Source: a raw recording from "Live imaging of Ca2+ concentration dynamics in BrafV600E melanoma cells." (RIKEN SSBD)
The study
The authors ask what triggers Ca2+ transients in mouse tumour cells, used as a proxy for prostaglandin E2 secretion. The archive holds intravital, cultured-cell and whole-mouse movies.

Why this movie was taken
It is one of a series of 3-minute recordings of parental or Tbxa2r-knockout cells in six dishes, as medium and then thromboxane receptor agonists were added. Here, serum-starved parental BrafV600E melanoma cells express GCaMP6s and receive 500 nM I-BOP, a thromboxane A2 receptor agonist. Addition time is not recorded (inferred: around the start). Inferred earlier steps: medium (11 min before), 10 nM (8 min) and 100 nM I-BOP (4 min), with no recorded washout. Wide-field, 40x, 0.568 µm per pixel; 19 frames about 10 s apart (4 s exposure), 0 to 180 s. Left: GCaMP6s in grey, brighter when cytosolic Ca2+ rises. Right: dF/F of the same field, black (0) through red and yellow to white (1 or more). F is each pixel's 20th percentile over the movie, so a rise lasting throughout is hidden; movement and focus shifts also appear. Field-wide brightness changes were subtracted; images are binned and lightly smoothed.

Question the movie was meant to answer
Does cytosolic Ca2+ change in these cells during the recording with I-BOP, and if so, in which cells and when?

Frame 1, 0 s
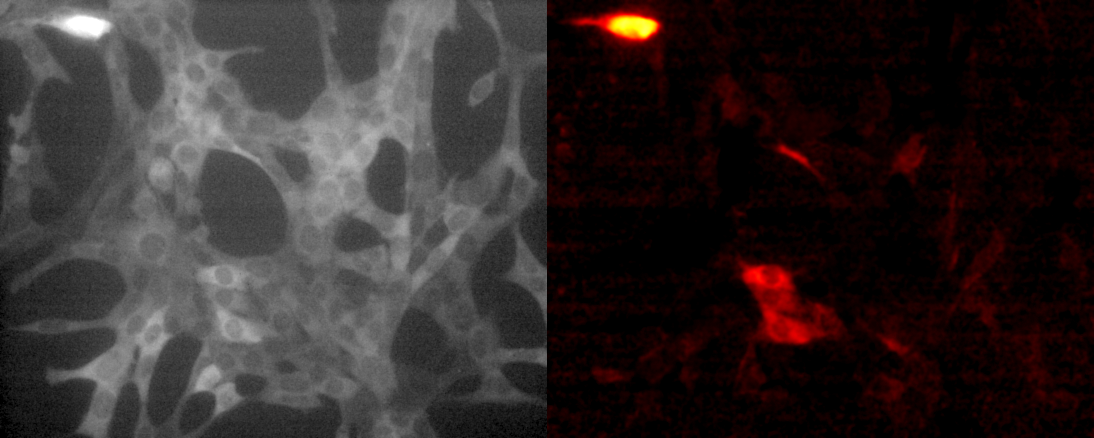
These parental BrafV600E melanoma cells form a connected sheet, with flattened bodies and stretched processes bridging cell-free gaps. GCaMP6s fills their cytoplasm and is weaker in the nuclei, which appear as dimmer ovals. In other cells, the thromboxane receptor (TP) couples largely through Gq to phospholipase C; the IP3 this makes releases Ca2+ from the endoplasmic reticulum (PMC13039517), and pumps then clear it. Raised Ca2+ can activate cytosolic phospholipase A2, freeing arachidonic acid for prostaglandin E2 synthesis, which is why Ca2+ serves here as a proxy for secretion. I-BOP at 500 nM tests whether TP can drive this, although the earlier doses may already have partly desensitised the receptor.

Activity is already sparse and uneven. One elongated cell at the sheet's edge has by far the strongest Ca2+ elevation relative to its own later low level, and a few touching cells share a moderate one. Their contact suggests a signal passed between neighbours, perhaps through gap junctions or a secreted messenger, but a single frame cannot show spread. A thin process bordering a gap is also raised, or has shifted slightly. Most cells sit near baseline; some bright ones lack dF/F, so they probably hold more sensor or steadily high Ca2+. With the addition time unknown, these elevations could be left over from earlier doses or early responses; spontaneous activity is less likely, because this same field was almost silent in the earlier medium recording.

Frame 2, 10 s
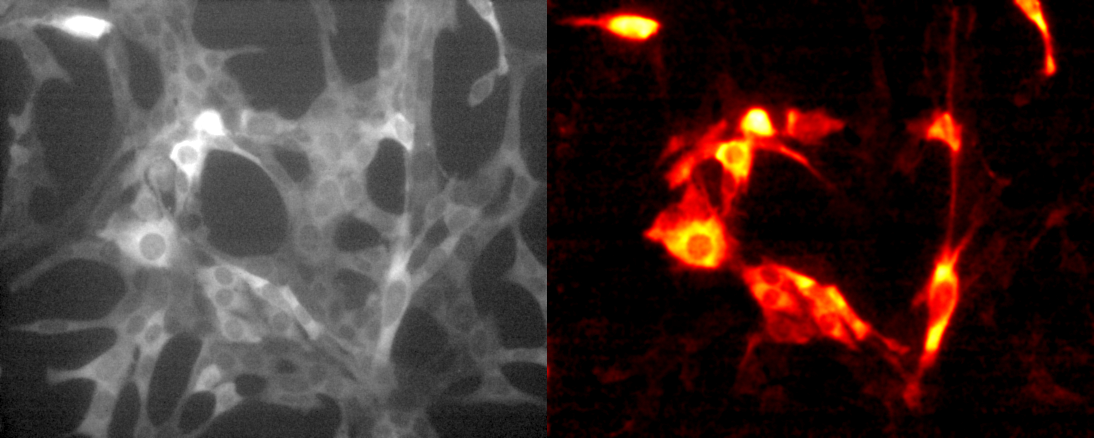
Ca2+ has now risen in several separate groups of cells within one 10 s interval. Beside the large gap, a compact cell, its ring-shaped neighbour and a large cell just beyond went from baseline to strong dF/F. Elongated cells along the far strand and a thin cell at the sheet's edge also rose. Such fast rises fit IP3-driven release from the endoplasmic reticulum, though Ca2+ entry could contribute. The smaller dF/F over nuclei may simply reflect less sensor there, so it does not show whether nuclear Ca2+ rose too.

In the group already active at 0 s, the lowest cell has dimmed slightly while adjoining cells on one side have risen, which supports spread between neighbours. The separate groups need not share a source; bathed I-BOP could have triggered each. Purely spontaneous firing is unlikely, since the same field in medium alone showed only a few weak rises, but carry-over from earlier doses remains possible. Most cells stay quiet, so responsiveness probably varies. The thin process now joins raised cells, making a real Ca2+ rise likelier than a shift. The first edge cell remains high.

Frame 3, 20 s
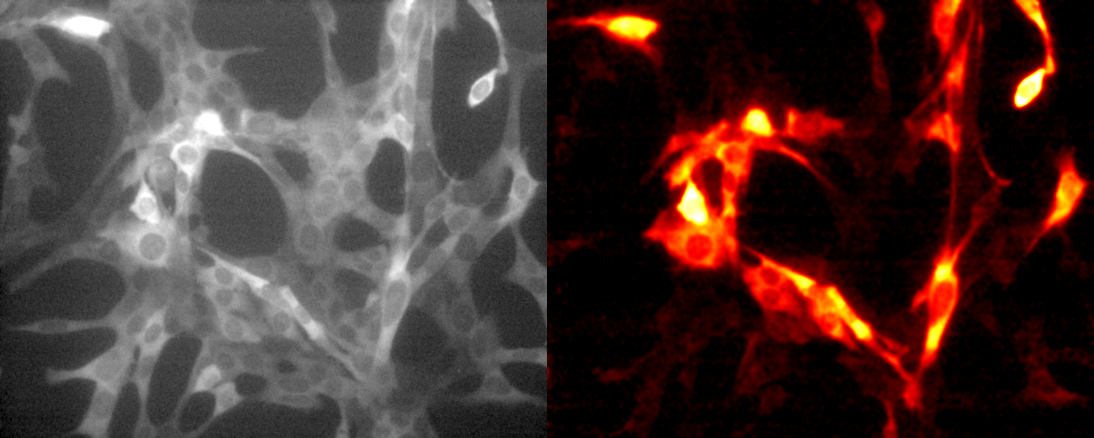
Ca2+ is now rising in further cells while some of the first responders come down, so the sheet is firing in staggered transients rather than one synchronous response. The clearest recruit is the small oval cell joined by a thin neck to the edge cell that rose by 10 s. It went from near baseline to about the top of the dF/F scale, an order that fits spread across the contact, though a later independent response to I-BOP is possible. A small cell wedged between the ring-shaped cell and the large cell beside the gap also jumped, as did cells higher along the far strand.

A spindle cell at the far edge rose with no strongly active neighbour in view, favouring its own trigger. Meanwhile the ring-shaped and large cells partly fell, as did much of the originally active group, while its gap-side cells stayed high. Pumps are probably already clearing Ca2+ there.

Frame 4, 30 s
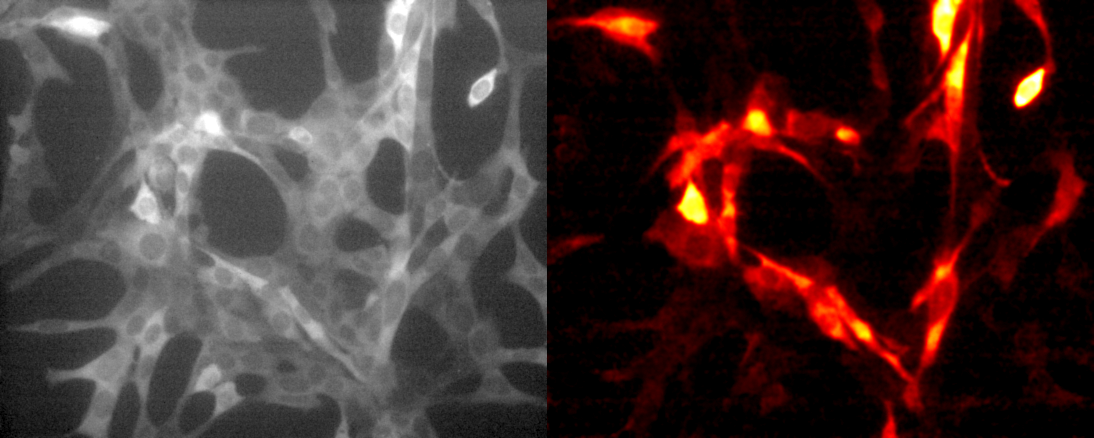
Ca2+ clearance now outweighs recruitment across much of the sheet, with transients still starting in a few cells. The ring-shaped cell and the large cell beyond it have both fallen to less than a third of their peak dF/F, within about 20 s of their rise. This probably reflects pumps returning Ca2+ to the endoplasmic reticulum and out of the cell as IP3 production wanes. The first edge cell and the far-edge spindle cell are also dimming. The small wedged cell stays near the top of the scale, so neighbours differ in how long release or entry outlasts clearance.

A small cell has newly fired at the tip of a modestly raised, now fading cell above the large gap, which fits spread by contact. Along the far strand, lower cells fade while upper ones brighten, suggesting relay, although staggered independent responses to I-BOP remain possible. The thin edge cell fades while its oval partner stays high, so their Ca2+ levels are not tightly equalised across the neck.

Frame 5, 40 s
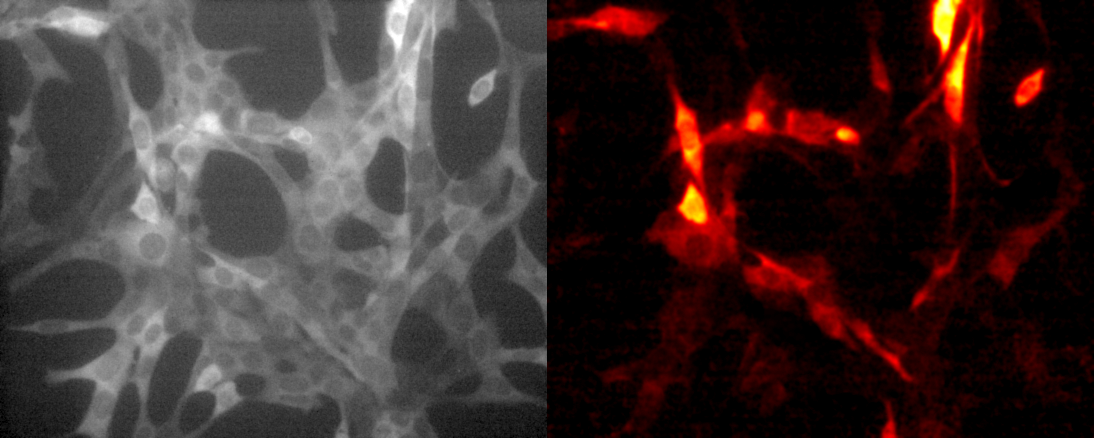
Clearance still dominates the sheet, while a few cells touching recently active ones start new transients. The clearest recruit is the elongated cell that meets the small wedged cell end to end: it goes from weak dF/F to a strong rise along its length, while the wedged cell, high since 20 s, continues to ease. Beyond the far-edge spindle cell, an adjoining cell rises modestly as the spindle fades. Both sequences fit delayed, short-range relay, although bathed I-BOP could trigger each cell independently. Above the large gap, the fading cell beside the newly fired small cell levels off rather than recovering; only its gap-ward flank, or a thin neighbour lying there, rises, so any signal returning from the small cell stays local.

Cells lining the large gap, the diagonal strand and the lower far strand fall together, and the oval cell loses much of its peak. Upper far-strand cells stay high, so pumping or continued IP3 production probably differs between cells.

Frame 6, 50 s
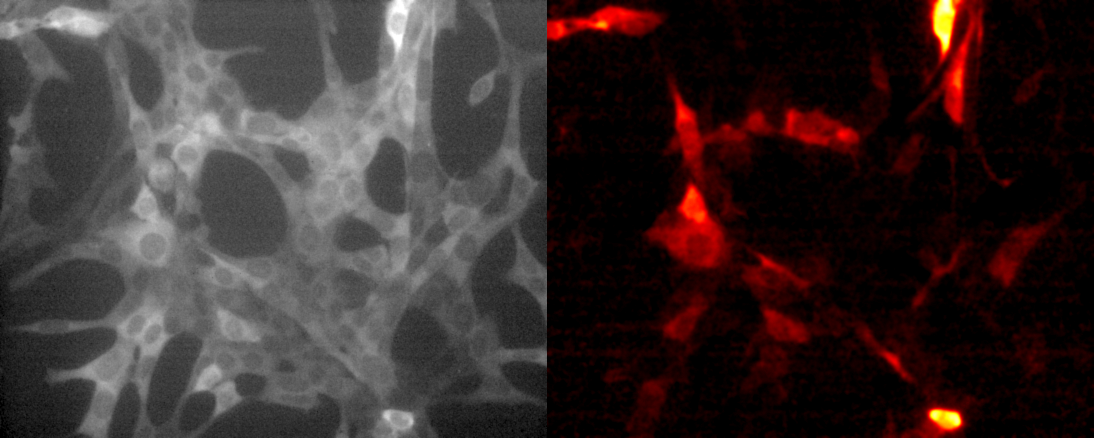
Ca2+ clearance is now bringing most responders down, while a few cells start new or repeat transients. The large cell under the small wedged cell has stopped falling and turns slightly upward as the wedged cell drops. If this is a new release, its endoplasmic reticulum still held or had refilled releasable Ca2+, and its TP response is not fully desensitised. Two cells further from the gap also rise modestly; this order fits relay, but I-BOP could drive each independently. At the sheet's edge, a cell at the far end of the first edge cell's thin process rises as that cell keeps fading.

A small cell beyond the lower end of the diagonal strand jumps from baseline to near the top of the scale. The strand's tip stayed raised as the rest faded, making it a possible but unproven source.

The oval cell in the open gap beside the far strand falls almost to baseline within 10 s. Because a thin neck joins it to the edge cell that fired before it, its transient cannot be taken as independent of contact. The uppermost far-strand cell stays high, so Ca2+ release or entry there still keeps pace with pumping.

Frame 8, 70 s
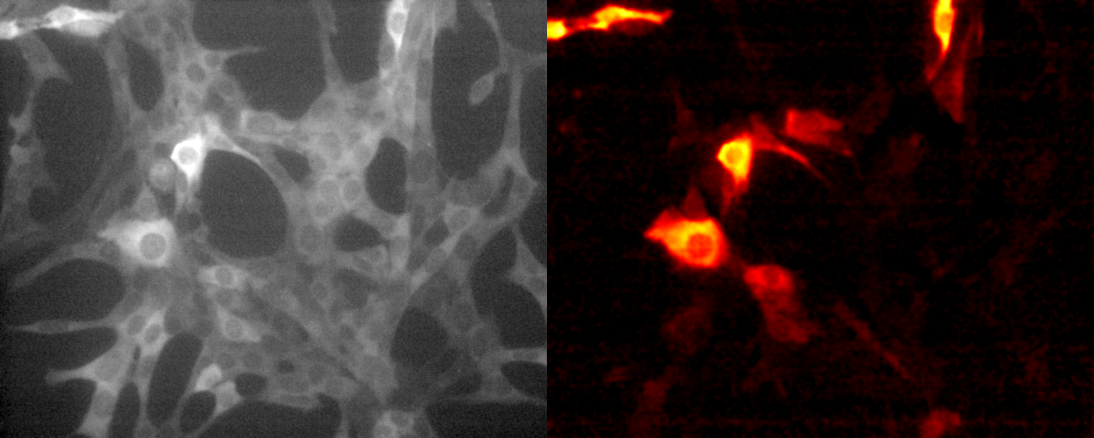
Several earlier responders are now firing again while most of the sheet clears its Ca2+, so the response includes repeated transients. The large cell that turned upward at 50 s climbs steadily to high dF/F, and the ring-shaped cell on the gap rim goes from near baseline to close to the top of the scale over 20 s. Its second rise looks more gradual than the first. Its compact neighbour, which fired with it at 10 s, stays low this time. Repeats like these fit cycles of IP3-driven release and store refilling under continued TP signalling, but two peaks cannot establish a rhythm.

The wedged cell keeps falling and the round cell between them stays low, which argues against simple relay from the large cell to the ring-shaped one. An arcing process along the rim rises with the ring-shaped cell, but it was also raised at 0 s while that cell was quiet, so it probably belongs to another cell. At the sheet's edge, a slender cell lying alongside the first edge cell surges by 60 s and the cell at its far end peaks at 70 s, while the first edge cell stays low; this order fits relay along the edge.

The small cell beyond the diagonal strand falls to low dF/F within 20 s, showing brisk clearance.

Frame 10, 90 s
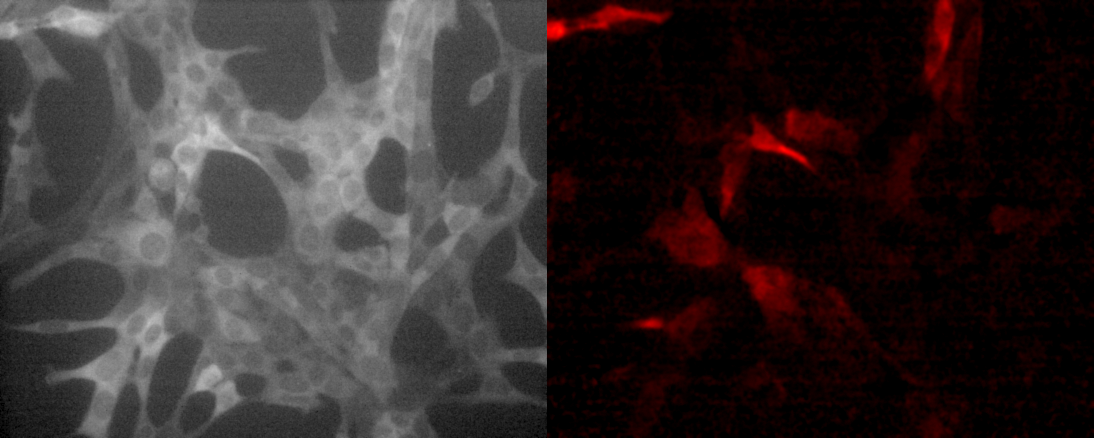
Ca2+ clearance now ends most of the second round of transients. The ring-shaped rim cell falls from near the top of the scale to moderate dF/F within 10 s and is low by 90 s, and the large cell declines almost in step. Probably IP3-driven release has slowed and pumps now dominate, despite continued agonist if no washout occurred. The gap-side cells of the first active group, also raised in this round, hold until 80 s before falling; the slender edge cell, its neighbour and the uppermost far-strand cell also fade.

The arcing process stays raised while the ring-shaped cell collapses, which further supports a separate cell whose Ca2+ clears more slowly.

By 90 s, a thin process entering the lower gap shows a local rise near its base, beside a cell that has been weakly raised on and off since 50 s. Local release or relay is possible, but so is slight movement. A cell beyond the far strand also rises weakly, so recruitment is now sparse.

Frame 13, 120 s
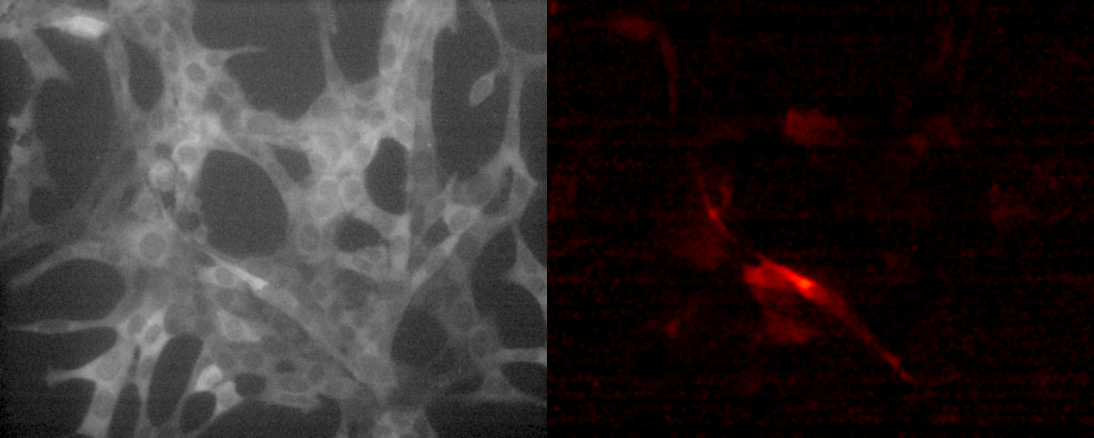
Most of the second round has ended, but a long spindle cell running diagonally away from the large gap fires a strong transient, probably its second: the same bright body was high at 10 to 20 s in the diagonal strand. Its far half rises first, by 100 s. By 110 s Ca2+ is high along its whole length and highest in the body nearer the gap; by 120 s the far half is almost back to baseline while the body stays moderately high. That order fits a wave within the cell, with IP3 receptors regeneratively releasing Ca2+ from one end towards the other. The path is uncertain, because sampling is every 10 s and another cell may overlap: part of the far end was raised alone at 50 to 60 s. The broad cell touching the body was already modestly raised and does not surge alongside, so strong release stays largely confined to the spindle.

The arcing rim process holds until 100 s, then clears. The lower-gap process brightens further, then fades in place, favouring a real local Ca2+ rise over movement. A thin process beside the large cell rises weakly from 110 s. With no recorded washout, this sparse firing may reflect partial desensitisation or refractory stores.

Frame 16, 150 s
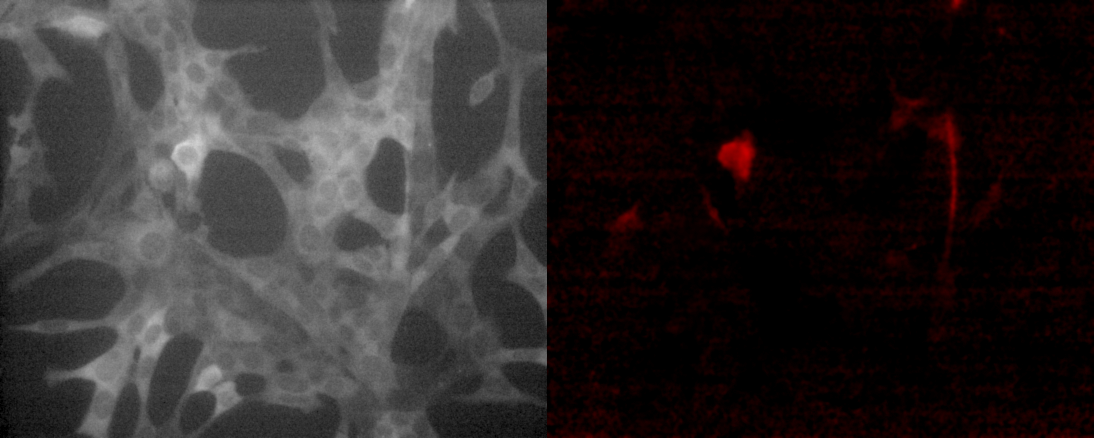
The sheet has largely cleared its Ca2+, but individual cells can still fire abruptly. The spindle cell falls to a weak signal by 130 s and is almost at baseline by 140 s. The broad cell touching it fades over the same interval, while a neighbour further from the spindle keeps a weak rise until 140 s, so cells of this group clear Ca2+ at different rates.

At 150 s the ring-shaped cell on the large gap's rim rises from near baseline, apparently starting its third transient after those at 10 and about 70 s. This suggests repeated IP3-driven release and store refilling, but the intervals are too few to establish a rhythm. Its round and large neighbours stay low, favouring a trigger within the cell over relay.

Along the far strand, a cell at the field's upper edge peaks at 140 s, when small patches rise weakly beside the smaller gap; a long process then brightens from there by 150 s. This could be relay or a wave along the process, though separate firing or slight movement remains possible. TP signalling therefore probably persists, and the near-silence of this field in medium makes purely spontaneous firing less likely.

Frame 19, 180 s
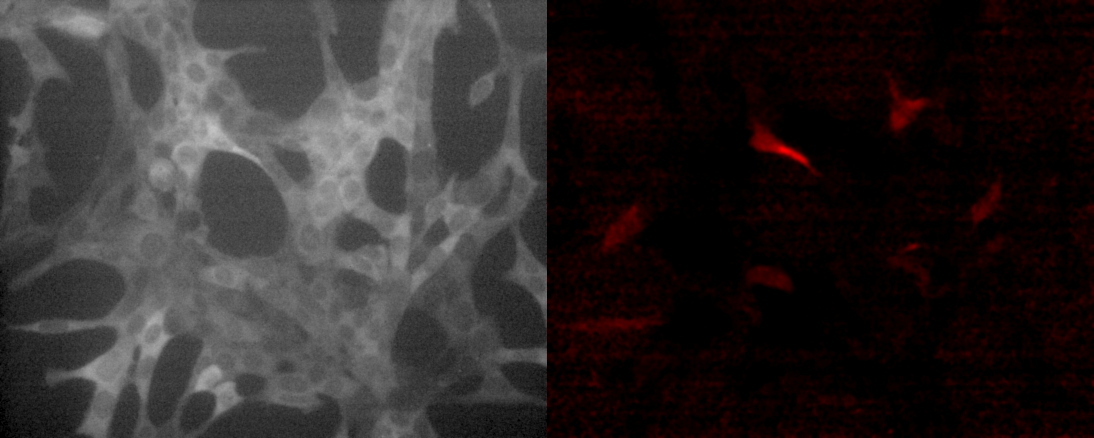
The sheet ends the recording still firing in scattered single cells. The ring-shaped rim cell's third transient reaches near the top of the scale at 160 s, is low by 170 s and gone by 180 s, so release and clearance each take about 10 to 20 s. Its peaks at about 10, 70 and 160 s are 60 and 90 s apart.

As it returns to baseline, the adjoining cell on the gap's upper rim fires, most strongly along its thin arcing process. This order fits delayed relay, but the same process was raised at 0 s while the ring-shaped cell was quiet, so it can also be active independently. The broad cell below the gap, part of the first active group, begins to rise weakly by 180 s.

Elsewhere, an elongated cell beyond the large cell holds a modest elevation from 160 s, suggesting slow release or entry nearly balanced by pumps. The long far-strand process clears by 170 s.

Cytosolic Ca2+ therefore changes in a shifting minority of cells throughout. The same field stayed almost silent in medium alone, which favours an agonist-driven response over spontaneous firing; Tbxa2r-knockout cells are still needed to assign it to TP, and carry-over from earlier doses is not excluded.

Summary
In other cells, TP receptors act through Gq and phospholipase C, whose IP3 releases endoplasmic-reticulum Ca2+ (PMC13039517); pumps then clear it. These melanoma cells produced a burst of staggered Ca2+ transients, followed by sparser repeats. At 0 s, one edge cell and a small contacting group were raised. By 10 s separate groups fired around the large gap and along the far strand, and activity was broadest at 10 to 30 s, with a peak at 20 s. Clearance dominated from 30 to 50 s, although the upper far strand stayed high. Around 70 s, the ring-shaped rim cell and the large cell fired again, while a slender cell beside the first edge cell surged at 60 s and its neighbour at 70 s; most of this round ended by 90 s. A diagonal spindle cell, already active at 10 to 20 s, fired strongly again from 100 to 120 s. The ring-shaped cell peaked a third time at 160 s. By 180 s only scattered cells were raised, mostly weakly. The decline probably reflects falling IP3 production, receptor desensitisation (known for human TPα; PMC2680961) or refractory stores, none of which was measured.

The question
Yes, cytosolic Ca2+ changes, in a shifting minority of cells. The broadest response is at 10 to 30 s, in cells around the large gap, along both strands and at the edges; later firing is sparser (50, 60 to 70, 110, 160 and 180 s). The medium-only recording of this same field shows only a few weak rises, none reaching a dF/F of 0.25, and the other 500 nM I-BOP recordings (two parental dishes, one dose label uncertain) also show bursts within the first 30 s. Spontaneous firing or fluid disturbance alone is therefore unlikely to explain the burst. The movie still does not prove that this dose acts through TP: cells were already active at 0 s, addition time is unknown, and earlier doses were not washed out. An elevation lasting throughout would be hidden by the baseline, and 10 s sampling can miss brief events. Attribution to TP needs the Tbxa2r-knockout recordings.

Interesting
1. The ring-shaped rim cell fired near 10, 70 and 160 s, and at 160 s its touching neighbours stayed low. This could be an intrinsic cycle of IP3 release and store refilling. The repeats are clear; a rhythm is not. Longer, faster imaging with a TP antagonist or phospholipase C inhibitor would test it.

2. Adjoining cells often fired in sequence, such as the thin edge cell and the oval cell joined to it by a neck (10 to 20 s), the wedged cell and its end-to-end partner (20 to 40 s), and the slender edge cell and its neighbour (60 to 70 s). Relay through gap junctions or secreted messengers is possible, with low to moderate confidence, because bathed agonist could trigger each cell with its own delay. Stimulating one cell with and without gap-junction or purinergic blockers would test relay.

3. The spindle cell's far half rose before its body (100 to 110 s), suggesting a regenerative intracellular wave. Confidence is low to moderate: at 10 to 20 s the body rose before the far tip, and part of the far end was active alone at 50 to 60 s, so direction may vary or another cell may overlap. Subsecond confocal imaging with IP3-receptor inhibition would test it.

